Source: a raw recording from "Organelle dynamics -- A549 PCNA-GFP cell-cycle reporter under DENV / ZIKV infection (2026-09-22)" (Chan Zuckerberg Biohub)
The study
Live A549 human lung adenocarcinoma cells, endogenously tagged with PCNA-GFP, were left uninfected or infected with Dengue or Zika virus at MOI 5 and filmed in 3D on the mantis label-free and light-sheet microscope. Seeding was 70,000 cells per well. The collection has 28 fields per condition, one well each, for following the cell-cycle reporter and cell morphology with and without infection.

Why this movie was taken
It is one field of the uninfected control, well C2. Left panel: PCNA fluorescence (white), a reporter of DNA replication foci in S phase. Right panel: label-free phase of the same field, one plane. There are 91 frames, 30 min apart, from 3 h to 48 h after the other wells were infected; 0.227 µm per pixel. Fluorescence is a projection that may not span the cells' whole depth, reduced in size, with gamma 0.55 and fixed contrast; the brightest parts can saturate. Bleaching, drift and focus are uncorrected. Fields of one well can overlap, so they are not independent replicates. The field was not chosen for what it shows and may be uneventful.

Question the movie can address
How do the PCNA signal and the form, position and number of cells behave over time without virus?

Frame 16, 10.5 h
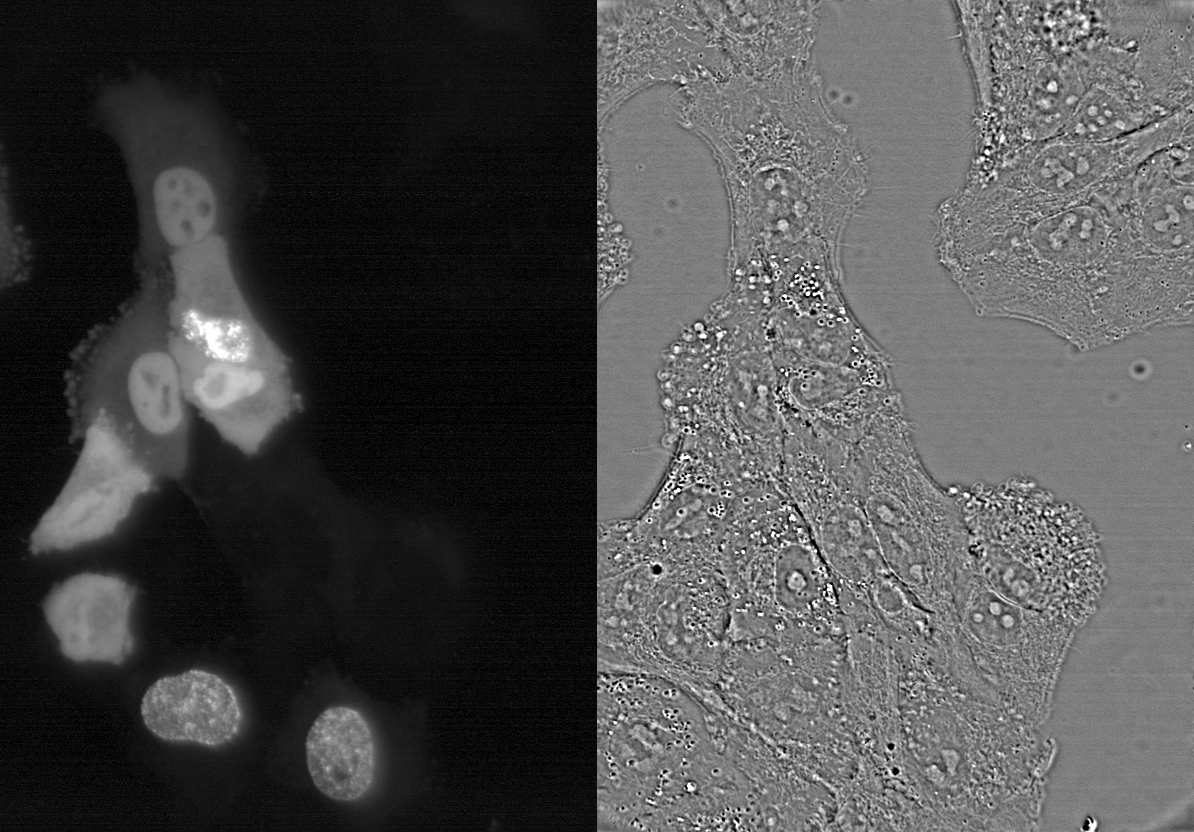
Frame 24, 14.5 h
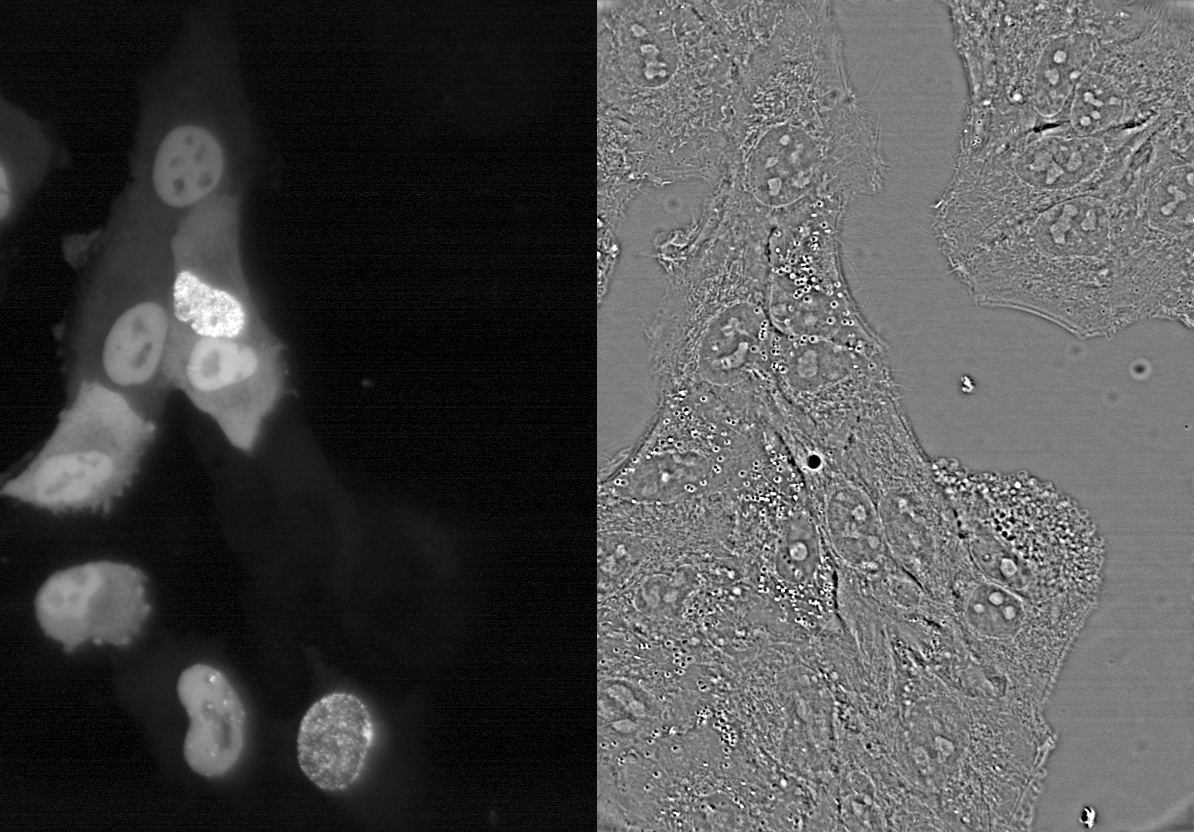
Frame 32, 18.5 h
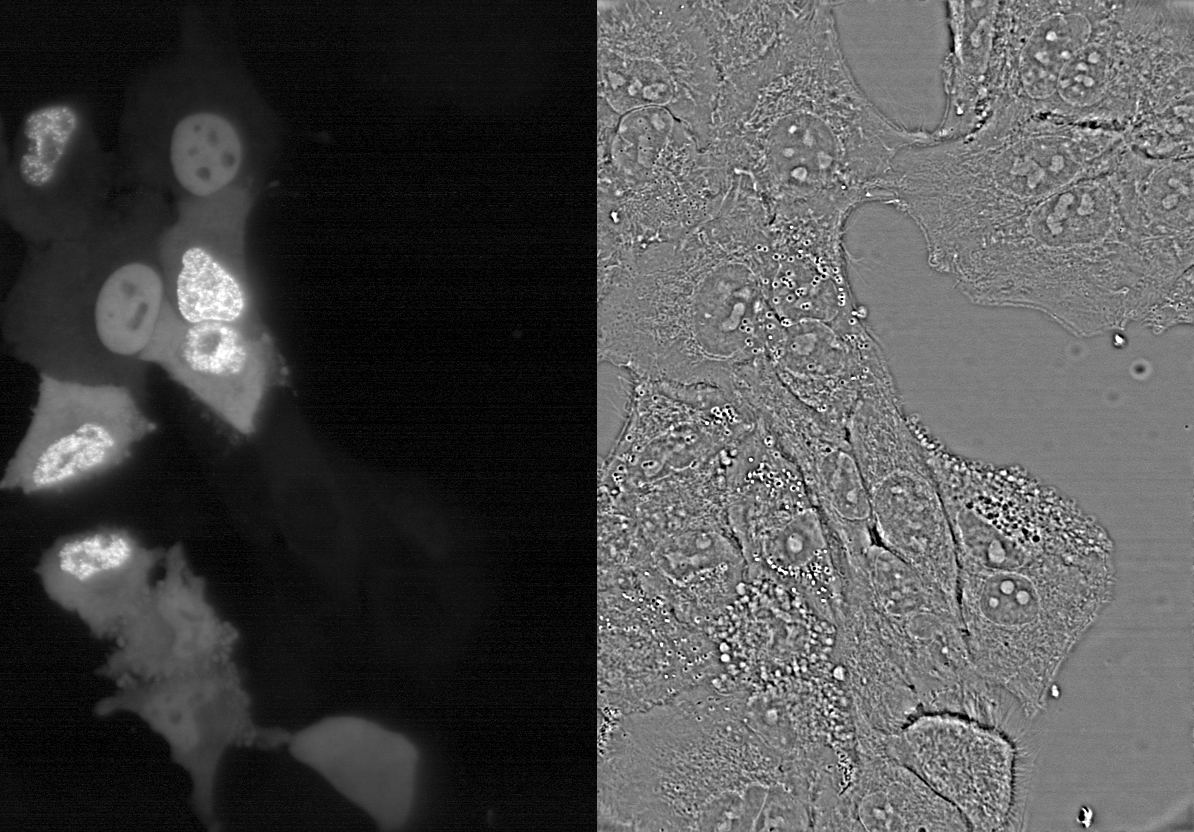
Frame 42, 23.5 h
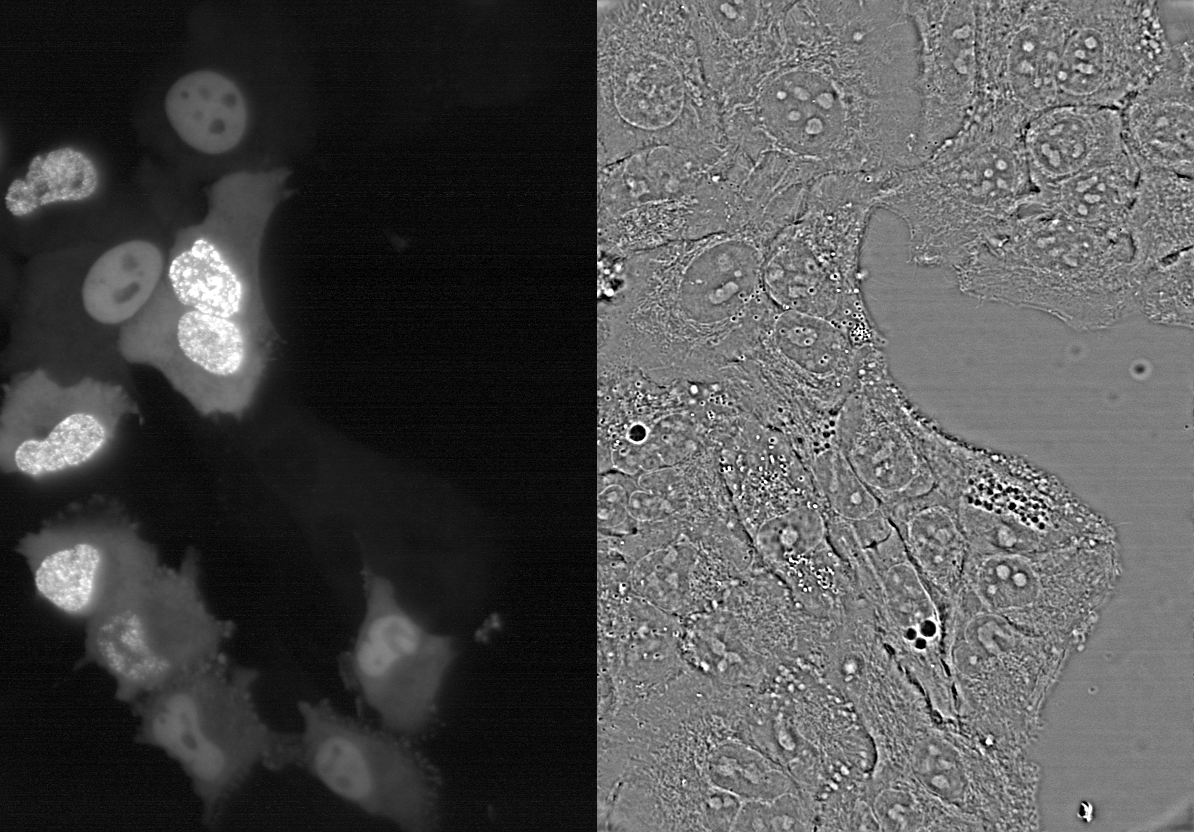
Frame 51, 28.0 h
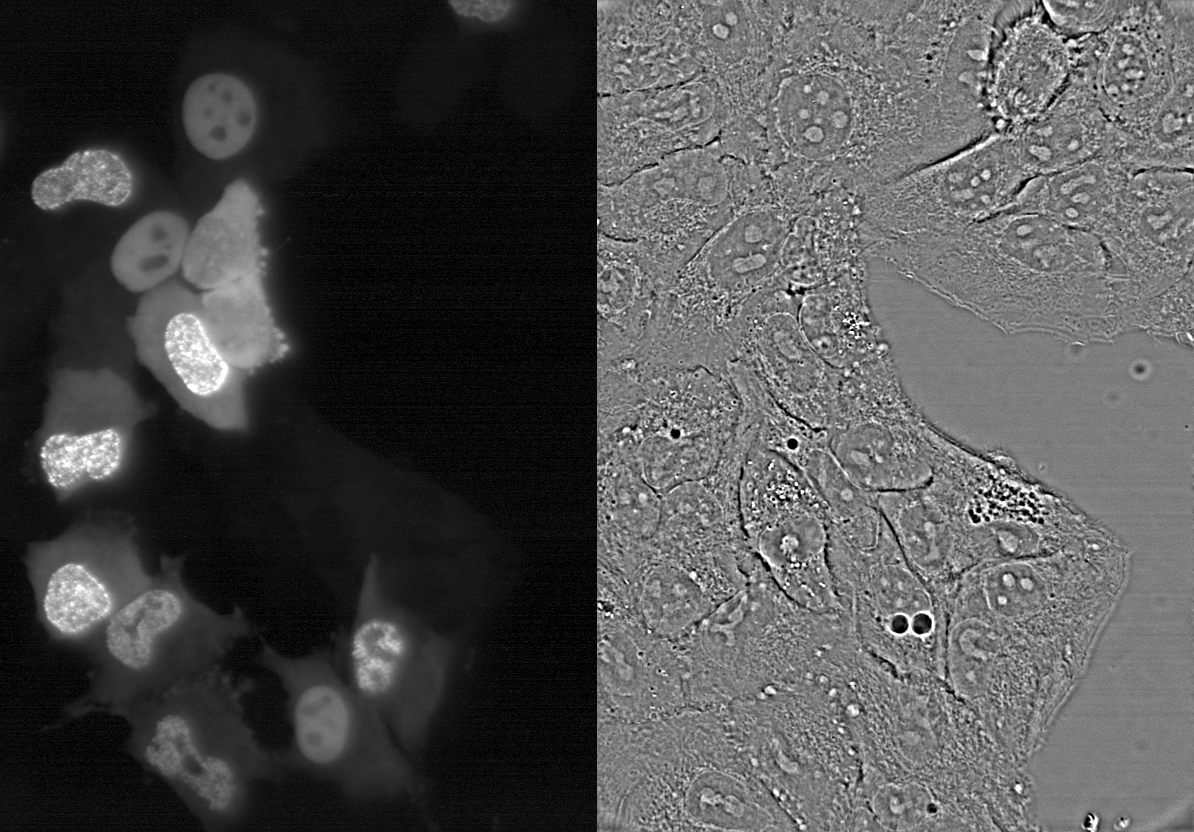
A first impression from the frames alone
S phase is uniformly long (about 12.5-17 h) regardless of PCNA-GFP brightness, G1 length or lineage. Seen: bright and dim nuclei all keep PCNA foci for similarly long periods. The four lower daughters enter at about 23, 26.5, 27.5 and 29 h and lose their foci at about 37, 39.5, 41-41.5 and 42.5 h, so each takes about 13-14 h and the order is kept. The dim lobed neighbour takes about 15.5 h. Earlier notes compare this with about 7 h in a PCNA-reporter HeLa line. Inference: because length does not scale with visible tag brightness, a simple tag-dose effect looks less likely. A shared cause such as light dose, nucleotide or origin limitation, or this A549 clone is more plausible. Entry timing varies while replication time stays nearly fixed.

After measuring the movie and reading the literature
DNA copying lasted 12.5-18 h in 32 cells
In one well of uninfected lung cancer cells, 32 of 32 nuclei whose replication spots could be followed from first to last kept them for 12.5 to 18 hours (about 15 on average), and spot duration was only weakly, and not significantly, related to how bright the tag was.

What this report cannot say comes first: no parental cells, EdU, light-dose series or second uninfected well were available, so no cause of the long S phase is tested.

What is seen: in the main movie 10 of 10 nuclei followed from first to last PCNA foci take 12.5-16.5 h, mean 14.3 h. The four lower daughters enter and leave in the same order after 14, 13, 13.5 and 13.5 h, as the first reader said. In four more fields of the same well 22 of 22 do likewise. Pooled, 32 of 32 complete S phases last 12.5-18 h, mean 14.8, CV about 10%. Three incomplete ones last at least 18, 16 and 12.5 h. Cells were hand-picked, and complete S phases only, so the true spread may be wider.

The stronger claim, uniform 'regardless of brightness, G1 length or lineage', is not established. Brightness varies 4.8-fold and explains little, but every correlation is positive (rho 0.22-0.61, p 0.06-0.32; 0.64 +/- 0.42 h per doubling). G1 was known for 6 cells, and its rank correlation with S, by hand, is about +0.56: undecided. Five inferred sister pairs differ by 0.9 h on average, less than random pairs should. S starting later is shorter (rho -0.46, p=0.008), and censoring hardly accounts for it; cells are related and fields differ, so this p value is optimistic. Entry is more variable: about 6-11.5 h in six cells, about 37 h in one.

Could the display make it? The projection may miss depth and blur mid-S foci, and 30-min sampling adds about a frame at each end. It does not plausibly create 12-18 h, because neighbouring nuclei switch foci on and off independently, through early, mid and late patterns, while G1 nuclei beside them stay smooth. Brightness is more exposed: gamma, partial depth, approximate masks and saturation in two nuclei could hide a tag effect.

Light: later S phases are not longer, which opposes accumulating damage but not a constant or early effect. In one Zika-well field two S phases took 12.5 and about 10 h; the second is below the control range, and virus confounds it.

The simplest reading is a long S phase belonging to this tagged line under these conditions, with more variable entry (about 0.6). The principle is known: PMC6423720 found in three other lines that each phase has its own timescale, phases are uncoupled and sisters correlate. What is left as new is a baseline number for this line in one well. The record has no paper, and searches found no A549 single-cell S length.

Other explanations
1) Light or replication stress from 3D imaging lengthening S: no dose series. Accumulating damage is opposed, since later S phases are shorter; a constant or early effect (for example recovery from seeding or start of imaging, which would also fit later shortening) is not excluded. The 10 h cell in the Zika well shows that this imaging does not always give 12.5 h or more, but virus exposure confounds it. About 0.15.
2) Tag effect: trend in the expected direction, 0.64 +/- 0.42 h per doubling, not significant; an all-or-none effect cannot be seen because all measured cells carry the tag. About 0.15.
3) Foci outlasting synthesis: late foci fade in 1-2 frames, so likely about 1 h or less; no EdU. About 0.05.
4) Selection: hand-picked, complete S phases only, so long ones and leavers are lost and the spread looks narrower. Real, size unknown.
5) Nucleotide or origin limitation: no data. The 7 h HeLa figure was not checked here and does not show that 15 h is abnormal.

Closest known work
Nearest: PMC6423720 (opened, passages): PCNA-mCherry in RPE, U2OS and H9; each phase has its own timescale, phases are uncoupled, sisters are correlated. Same: PCNA-timed S, and our inferred sisters also tend to agree. Differs: cell lines, 113-130 cells per line, 10-min frames; no reporter-brightness test in the passages read. Left as new: only an S-length number for this tagged A549 line in one well, with a weak brightness trend.
PMC5464964 (opened, passages): endogenous mRuby-PCNA in RPE-1, variable G1 and cyclin D1; no S length against tag level in the passages read.
PMC11311332 (opened, passages): tagged replication proteins; says phase lengths vary among cells under identical conditions; no A549 found.
PMC3447815 (abstract only): PCNA chromobody, early, mid and late S patterns.
PMC11124252 (abstract only): short-wavelength laser causes PCNA accumulation in irradiated S-phase nuclei.

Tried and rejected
Whole-field texture map: dominated by cell edges. Automated tracks merged or swapped neighbours (knobbly pair, lower daughter a, nuclei of 0178); an apparent 21 h S was a swap and is 13.5 h. A table script failed, replaced by a check. Brightness is from frames within S near each seed, not a strictly matched stage; many masks hit the area cap or include halo. Weak cases: 0080 no. 3 (12.5 h) and the lower 0099 nucleus (15.5 h) run along the field edge. My earlier remark that censoring partly explains the onset trend was withdrawn: follow-up was at least 18 h for 31 of 32 cells.

